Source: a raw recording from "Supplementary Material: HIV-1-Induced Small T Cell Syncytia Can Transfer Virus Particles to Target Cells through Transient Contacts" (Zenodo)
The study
The authors film HIV-1-infected human T cells, including syncytia (cells with more than one nucleus), in lymph nodes of living humanized mice and in 3D gels, and examine how they move and interact with other T cells.

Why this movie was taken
It is the lymph node recording of infected and uninfected cells together. Human central memory CD4+ T cells made in vitro, either infected with HIV-GFP (green) or uninfected and labelled with CellTracker Orange (red), were put into the footpad of BLT mice pretreated with the antiretrovirals FTC and TDF. The draining popliteal node was prepared for multiphoton imaging 12 h later. The authors identify a syncytium among the green cells; no label marks it here. Yellow is red-green overlap; white, grey and blue speckle is not described. Each frame is a maximum projection of 11 planes 4 µm apart, so overlap need not mean contact. Frames are 15 s apart, about 0.55 µm per pixel. Two excerpts, 3:00-7:30 and 12:00-16:30 (min:s), are separated by 17 black frames (unpublished interval); they are inferred to be one recording, and red cells cannot be followed across the gap. Removed drawn circles may leave a faint ring. No stimulus is recorded.

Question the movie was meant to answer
How do uninfected T cells move and behave near an infected syncytium, and what, if anything, happens when they meet?

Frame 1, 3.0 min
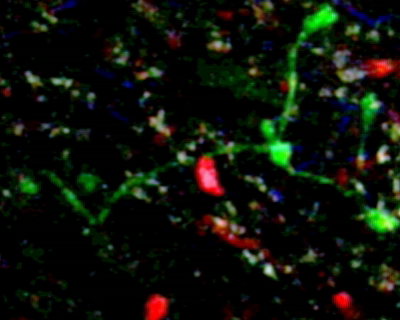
These are human central memory CD4+ T cells in a mouse lymph node. Such cells normally crawl quickly through the packed tissue, averaging more than 10 µm/min [PMC4865483], with a leading edge in front and a contractile uropod behind, touching neighbours briefly. Infected cells make GFP from the viral genome, so it fills their cytoplasm; uninfected cells carry CellTracker Orange. Infected cells can display HIV Env, which binds CD4 and coreceptor on a neighbour. That can lead to adhesion, virus transfer or membrane fusion, the route to a syncytium. FTC and TDF block reverse transcription, limiting new infections, but not Env-driven fusion. The movie tests whether meetings with a syncytium end in passing, sticking or fusing; fusion should mix the two dyes.

At the start, one infected cell appears enormously stretched: a compact body sends thin processes in several directions, one about 150 µm long and bent sharply, another ending in a bright swelling. It is probably the syncytium, although nuclei are unlabelled and overlapping cells could mimic branches. In earlier intravital work, HIV-infected T cells more than 100 µm long were multinucleated, and their formation depended on Env [PMC6024644]. An elongated uninfected cell, polarised as if crawling, lies against the long process, but contact is unproven in this 40 µm projection. It shows no obvious GFP, so there is no sign of fusion yet.

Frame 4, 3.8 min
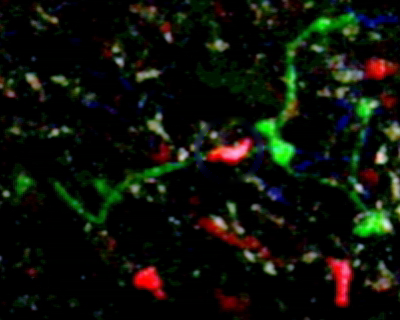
The uninfected cell beside the long process reorients and crawls along it instead of stopping or passing straight across. It first lay crosswise, then rounded up and put a protrusion toward the infected cell's body; by 3.5 min it was elongated along the process, and it has since advanced toward that body. This could be Env-CD4 adhesion, or simply guidance by the same tissue channel. Neither dye has spread through the other cell, and the brief overlap at its rear edge at 3.5 min is no evidence of fusion. Other uninfected cells also crawl, one trailing a narrow tail.

Near the far bend, a rounded GFP-bearing cell or lobe, separate from the process at 3.2 min, stretches until it meets it at 3.5 min. By 3.8 min the lobe holds less GFP while a bulge appears on the process at the meeting point. That fits a side branch being drawn in, or a small infected cell joining; with GFP in both partners, fusion and overlap look alike. The presumed syncytium keeps its body nearly in place while its upper swelling elongates and turns, drawing the process around a bend, probably like a leading edge pulling against an anchored rear. The process fades beside the uninfected cell, but the removed circle lies there, so breakage is unproven.

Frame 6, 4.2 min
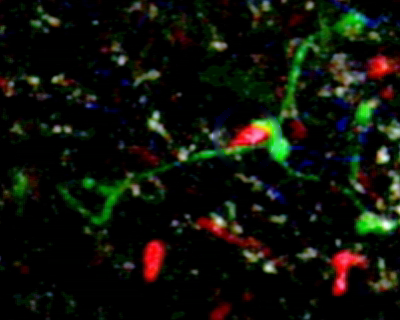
The uninfected cell has now reached the presumed syncytium's body, having followed the process right up to it. Its front advanced first, and by 4.2 min it lies under or against the body's upper lobe, which curves around its leading end. The overlap is confined to that rim, while CellTracker Orange stays inside the cell and GFP outside it, as expected for two intact cells pressed together or stacked in depth. Env-CD4 adhesion could hold such a contact, but 15 s of overlap cannot show it. The process can now be seen running past the cell to the body, so its earlier fading was not a break. A dimmer uninfected cell slips from the base of the upper process to its other side without stopping, so nearness alone does not trap T cells.

Near the far bend, the infected lobe appears to merge into the long process: it forms a bright bead there at 4.0 min, then the bead flattens and the process thickens toward the bend, leaving a small rounded remnant apart. GFP-bearing cytoplasm is probably entering the process, from a retracting branch or from a fused infected cell. The syncytium's leading end gathers into a compact swelling as the process behind it thins, probably because cytoplasm flows forward while the body stays anchored. The thin strand toward the neighbouring infected cell now shows a gap, either rupture or dimming.

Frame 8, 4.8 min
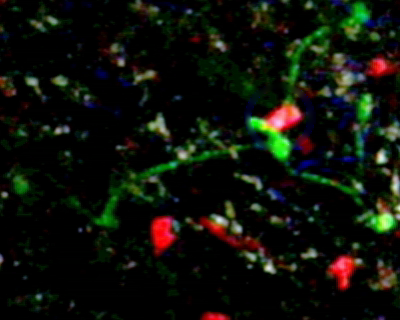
The uninfected cell does not stop at the presumed syncytium's body. It crawls across the upper lobe and in 30 s moves about one cell length, to the base of the upper process, without slowing and keeping its front-to-back polarity until it shortens by 4.8 min. The lobe that had curved around its front now projects behind it as a short finger along its rear edge. Adhesion, perhaps Env-CD4, could be dragging the lobe, but the passing cell may simply have pushed it aside or crossed at another depth. Overlap stays at that edge and neither dye fills the other cell, so there is still no sign of fusion.

The body remains nearly in place while the leading swelling advances farther. On the long process, the last of the merging lobe disappears and GFP gathers at the bend, while the arm beyond it fades to well under half its brightness at 4.2 min. Cytoplasm therefore seems to pool at the bend, supplied by the merged lobe and perhaps by the far arm as it thins or retracts, though loss of focus could add to the fading. The strand toward the neighbouring infected cell is traceable from near the body again, so the earlier gap was probably not a lasting rupture.

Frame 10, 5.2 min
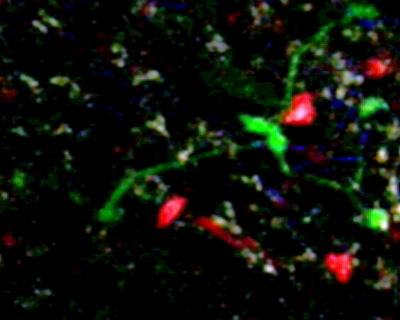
The uninfected cell now leaves the presumed syncytium's body, so the encounter ends in passing rather than capture or fusion. Its tapered rear still points to the upper lobe at 5.0 min, probably a uropod with its last contact there, but by 5.2 min a gap separates the two and the cell has become compact and wedge-shaped. The earlier overlap is gone, and the cell keeps its CellTracker Orange without visible GFP, which supports two intact cells that touched or crossed for about a minute. Any Env-CD4 adhesion was too weak or too brief to hold it. The cell still lies beside the base of the upper process, so it could touch again there.

The lobe keeps extending away from the departing cell, which weakens my idea that the cell was dragging it; the syncytium is probably protruding by itself. The body narrows into a tail toward the neighbouring infected cell, with a gap again in the strand beyond, while the leading swelling spreads sideways. Another uninfected cell elongates and crawls toward the long process.

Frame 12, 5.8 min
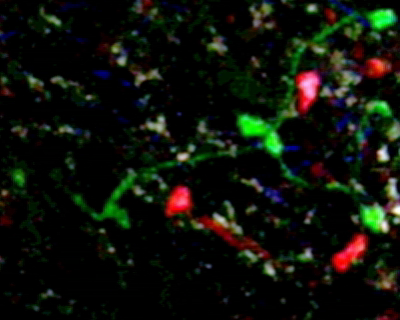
The uninfected cell that left the syncytium's body resumes crawling, now up alongside the upper process. It stretches out a narrow front by 5.5 min, then its bulk fills the front and a tapered rear trails toward the body, the usual protrude-and-contract cycle. Running parallel to a second process fits weak adhesion or a shared tissue path. It keeps CellTracker Orange with no visible GFP, so the encounter has left no sign of fusion or lasting arrest.

As it moves off, the upper process can be traced into the notch between the body's two lobes, which now narrows. The leading end becomes a larger, brighter swelling farther on, probably from forward cytoplasmic flow, though refocusing could contribute. Beyond the bend, the far arm is traceable again, so its earlier dimming was probably not permanent retraction, and a short lobe extends there. The strand toward the neighbouring infected cell is again nearly continuous. Another uninfected cell elongates toward that neighbour, but contact is not clear.

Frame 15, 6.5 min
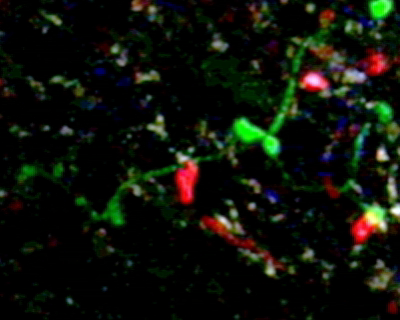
New encounters begin while the first uninfected cell pauses. That cell rounds up beside the upper process, then broadens crosswise with little net advance, slowing from over 20 to about 5 µm/min, probably while it repolarises. It stays free of visible GFP.

A second uninfected cell sends out competing protrusions at 6.0 min, commits to one, and by 6.5 min its front reaches the long process, where it may touch or be about to cross. A third meets the neighbouring infected cell: their edges meet at 6.0 min, and overlap appears at 6.2 min and persists at 6.5 min. Both dyes remain strong outside that zone, so intact cells pressed together or stacked in depth explain it better than fusion. Env-CD4 adhesion is possible, but about 30 s is too short to tell. A dimmer uninfected cell, probably the one that slipped past the upper process earlier, reaches the strand between body and neighbour at 6.0 min and lies across it at 6.5 min.

The presumed syncytium's leading swelling advances and rounds up as the process just behind it fades, probably by thinning, while the process nearer the body brightens. The body stays anchored, its lower lobe rounding as the strand toward the neighbour dims again; the dim cell lying across it may hide part of it.

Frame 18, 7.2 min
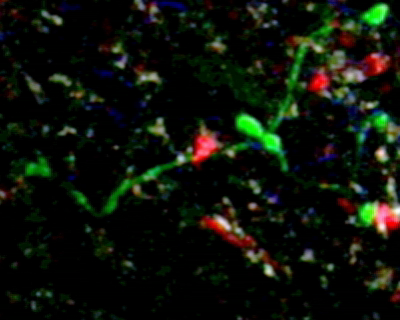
The second uninfected cell crosses the presumed syncytium's long process without being captured. It straddles the process at 6.8 min, and by 7.2 min its bulk lies on the far side, with a tapered rear still at the process. It does not slow while crossing, and the process stays traceable on both sides, so the cell probably squeezed past or crossed at another depth.

The third uninfected cell passes over or under the neighbouring infected cell. At 6.8 min nearly all of that infected cell overlaps CellTracker Orange; the overlap then shrinks until the two lie side by side at 7.2 min, the uninfected cell on the opposite side from where it arrived. Because both dyes separate again after nearly complete overlap, fusion is very unlikely. They have remained close for over a minute, however, so transient adhesion is possible. The dimmer uninfected cell has cleared the strand to this neighbour and now lies beyond it. The first uninfected cell stays beside the upper process but dims and shrinks, probably because it is leaving the imaged depth.

The syncytium keeps its body anchored but sends cytoplasm into a tail from the lower lobe. The tail joins the strand at 7.0 min, then appears as a brighter stub with a gap beyond. At the far bend the lobe narrows into the process, probably by retraction, while the leading swelling elongates and stops advancing.

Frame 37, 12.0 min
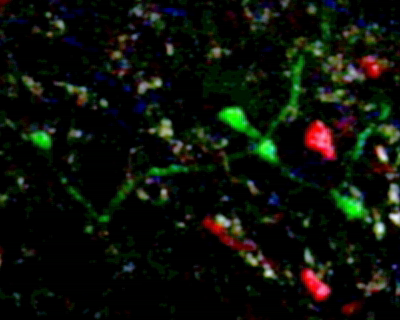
Just before the unseen interval, at 7.5 min, the second uninfected cell lies clear of the long process, but the third is still pressed against the neighbouring infected cell, so its release is not seen. The presumed syncytium keeps its stretched form across the missing four and a half minutes, assuming both excerpts are one recording. Its lower lobe sits in nearly the same place and the long process still turns at the same bend, so its anchorage and probably a tissue obstacle persist. The upper lobe has moved outward by about 15 µm and is joined to the lower one by a narrow neck, probably as cytoplasm flows into it. The long process has dimmed near the body, through thinning or a change of depth. The leading swelling is no longer visible, having left the field or the imaged depth.

The neighbouring infected cell, if it is the same one, is now elongated and tapers toward the faint strand from the body, suggesting tension or a tether, though fusion is unproven. A second thin GFP-bearing arm leaves its other side. No uninfected cell overlaps it or the long process at 12.0 min, which argues against lasting capture there, although cells cannot be identified across the gap. A large polarised uninfected cell, of unknown history, lies near the body without touching it, and shows no visible GFP.

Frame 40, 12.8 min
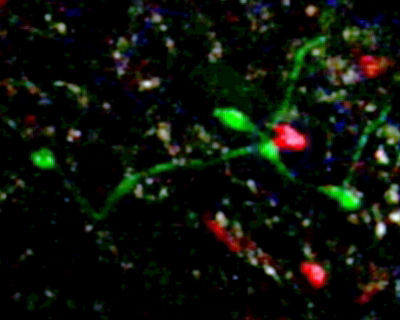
A new encounter begins as the large uninfected cell crawls up to the presumed syncytium's body. It pushes a blunt front toward the body at 12.2 min, shifts its bulk forward with a narrow rear trailing at 12.5 min, then draws the rear in and lies flush against the body at 12.8 min, by the base of the upper process. The edge between CellTracker Orange and GFP stays sharp, so there is no sign of fusion, and one frame of apposition cannot reveal Env-CD4 adhesion.

The strand to the neighbouring infected cell is continuous at 12.2 and 12.5 min, then separates into a stub on the body and a tapered tip on the neighbour. That fits a stretched tether, though earlier gaps closed again, so rupture is unproven. The syncytium's long process fills in toward the body while the far arm dims and its end swelling rounds up and shifts toward the bend, probably because cytoplasm is redistributing along the process as the far arm retracts.

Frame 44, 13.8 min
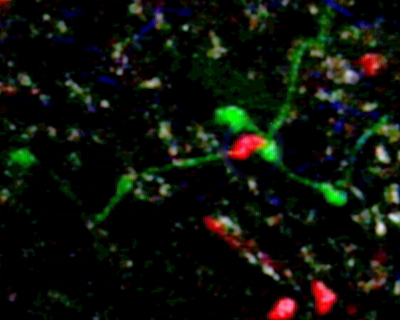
The uninfected cell crosses the presumed syncytium's body in about a minute instead of being captured or fusing. Its front curls over the lower lobe at 13.0 min, it straddles the lobe at 13.2 min, and by 13.5 min its bulk has passed to the side where the long process begins. The overlap follows its middle and then its rear, shrinking to a rim by 13.8 min, while the lobe regains GFP without lasting CellTracker Orange. That fits an intact cell bending past a thin obstacle or crossing at another depth. Its rear still touches or overlaps the lobe, so brief Env-CD4 adhesion remains possible.

The strand to the neighbouring infected cell becomes continuous as that cell shifts toward the body, so the separation at 12.8 min was not lasting rupture. The strand probably is a tether under tension, or the neighbour may be a lobe of the syncytium. The long process thins, leaving a bulge before the bend, while the end swelling dims and moves away from the bend, weakening my retraction idea.

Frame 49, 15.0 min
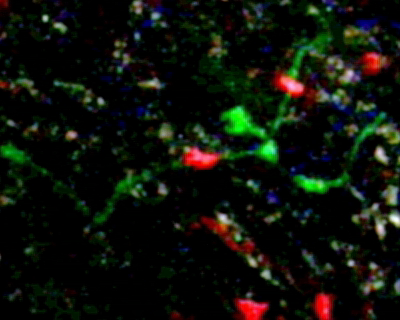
The uninfected cell breaks away from the presumed syncytium's body, so this second encounter with the body also ends in release. A gap opens by 14.0 min, and the overlap at its rear is gone. The cell then moves onto the long process, rounds up at 14.5 min, and by 15.0 min has re-elongated along it, heading away from the body. This reverses the first cell's route, which suggests a shared tissue path or weak adhesion rather than one-way attraction. It shows no visible GFP. Another uninfected cell comes into view beside the upper process at 14.5 min and overlies it by 15.0 min, with the process traceable on both sides; whether it touches is unknown.

The neighbouring infected cell shifts toward the body by about 13 µm, with its pre-existing arm still attached on the far side. From 14.0 to 14.5 min the strand and that arm form one line, from which the cell's bulk hangs as a side bulge before flattening into it. That favours one stretched structure with a travelling bulge over a separate cell held by a tether, though overlapping processes could mimic it. The strand thickens by 14.5 min, then fades to a gap at 15.0 min as the lower lobe becomes triangular, with processes at its corners as if under tension. The far end swelling moves farther from the bend and its arm reappears, so that arm is stretching, not retracting.

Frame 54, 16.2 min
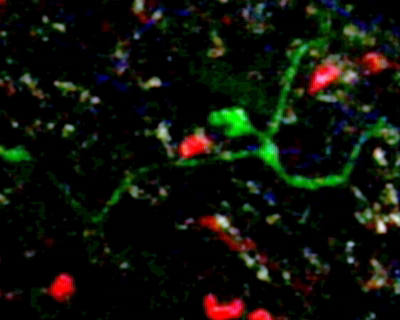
Both uninfected cells leave the presumed syncytium's processes without sticking or fusing. The one over the upper process shifts across it, stretches a narrow front away by 15.8 min while its rear still meets the process, and is clear by 16.0 min. The one on the long process slides off sideways, rounds up by 15.8 min, then elongates back toward the body, close beside the process. Its reversal weakens the idea that it was following the process as a one-way track. Both keep CellTracker Orange with no visible GFP, and the processes remain traceable where they lay.

The strand to the neighbouring infected cell reconnects by 15.5 min and thickens into a broad band by 16.2 min, as that cell's bulk spreads toward the body. The gap at 15.0 min was therefore not lasting rupture. The neighbour now looks more like a syncytium lobe exchanging cytoplasm through a stretched neck, although two closely apposed or newly fused GFP cells would look the same. The upper lobe also extends outward, while the far arm fades again.

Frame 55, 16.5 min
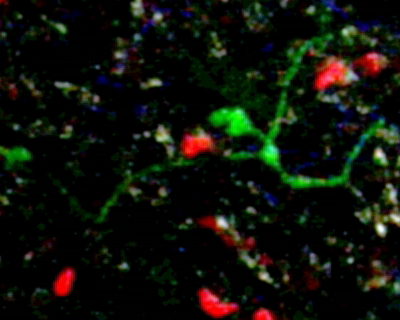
The excerpt ends with both recently met uninfected cells free of capture. The one beside the upper process draws in its tapered rear, broadens and shifts slightly farther away. The one beside the long process shortens and broadens with little advance toward the body, probably pausing to repolarise. Neither shows GFP filling it. The process next to that second cell dims to a gap while remaining visible on both sides; since earlier gaps closed again, thinning or a change of depth is likelier than breakage.

The presumed syncytium's lower lobe rounds up as its connection to the neighbouring infected cell narrows but stays continuous, supporting a shared or tightly tethered structure without proving one cytoplasm. The far end swelling becomes more compact.

Across both excerpts, uninfected cells that reach the body or processes overlap them for seconds to about a minute, then leave with their dyes unmixed. The exception is the cell that met the neighbouring infected cell: it was still beside it after about a minute and a half, when the first excerpt stopped. Any Env-CD4 adhesion whose end can be seen was transient; virus transfer cannot be judged from these labels, and later fusion or infection remains untested.

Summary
Human T cells crawl through the node by pushing out a front and contracting the rear. HIV Env on an infected cell can bind CD4 on a neighbour, leading to adhesion or fusion. The presumed syncytium stays anchored and stretched from 3.0 to 16.5 min, its roughly 150 µm long process turning at nearly the same bend, while its lobes and swellings change shape, probably as cytoplasm is redistributed.

Uninfected cells keep moving around it, those tracked past it at about 20-25 µm/min. One follows the long process to the body, overlaps it from 4.2 min and separates by 5.2 min. A second crosses the long process at 6.5-7.5 min, while a third passes across the neighbouring infected cell and is still beside it at 7.5 min, when the excerpt stops. Another reaches the body at 12.8 min, bends across it and separates by 14.0 min, then moves along the long process. One more crosses the upper process and is clear by 16.0 min. The closest signs of joining are between GFP-bearing structures: a lobe merges into the long process at 3.5-4.5 min, and the strand toward the neighbouring infected cell, after repeated fading, becomes a broad band by 16.2 min.

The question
The movie answers this partly. Uninfected cells that meet the presumed syncytium's body or processes deform, overlap for seconds to about a minute without slowing as they cross, and leave. No lasting capture there and no dye mixing is visible; only the meeting with the neighbouring infected cell, lasting at least a minute and a half, has no visible end. The clearest sequences are 3.8-5.2 min and 12.5-14.0 min at the body, and 6.5-7.5 min and 14.5-16.0 min at the processes. In vitro and in some in vivo work, most contacts between infected and uninfected cells also dissolve without fusion [PMC3970140], although in the spleen of humanized mice infected cells formed stable contacts in which Env arrested target T cells [PMC6024644].

Overlap across 40 µm of depth does not prove contact, so some encounters may be near misses. Brief Env-CD4 adhesion is possible but unproven. The movie does not test virus transfer or later infection, has no comparison with encounters between uninfected cells, and hides four and a half minutes.

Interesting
1. The neighbouring infected cell moves toward the body along the strand, keeping a second arm behind it, and flattens into one continuous band (12.0-16.5 min). It may be a lobe of the same syncytium, a tethered cell or a newly fused one. I am fairly sure they are physically linked, but unsure that they share cytoplasm. Photobleaching GFP in one part, with a nuclear label, would test this.

2. A separate-looking GFP-bearing lobe meets the long process near its bend, empties as the process beside it brightens, and GFP then pools at the bend (3.2-4.8 min). It could be a retracting side branch or a small infected cell fusing; the transfer is fairly clear, its cause is not. Infected cells carrying two different reporters, with a nuclear label, could separate these.

3. Uninfected cells move along the long process in both directions (toward the body before 4.2 min, away at 15.0 min). This could reflect a shared tissue path or weak adhesion. My confidence is low with so few cells. Tracking in 3D with CD4-blocking antibody or Env-deficient virus, and a stromal label, would help.

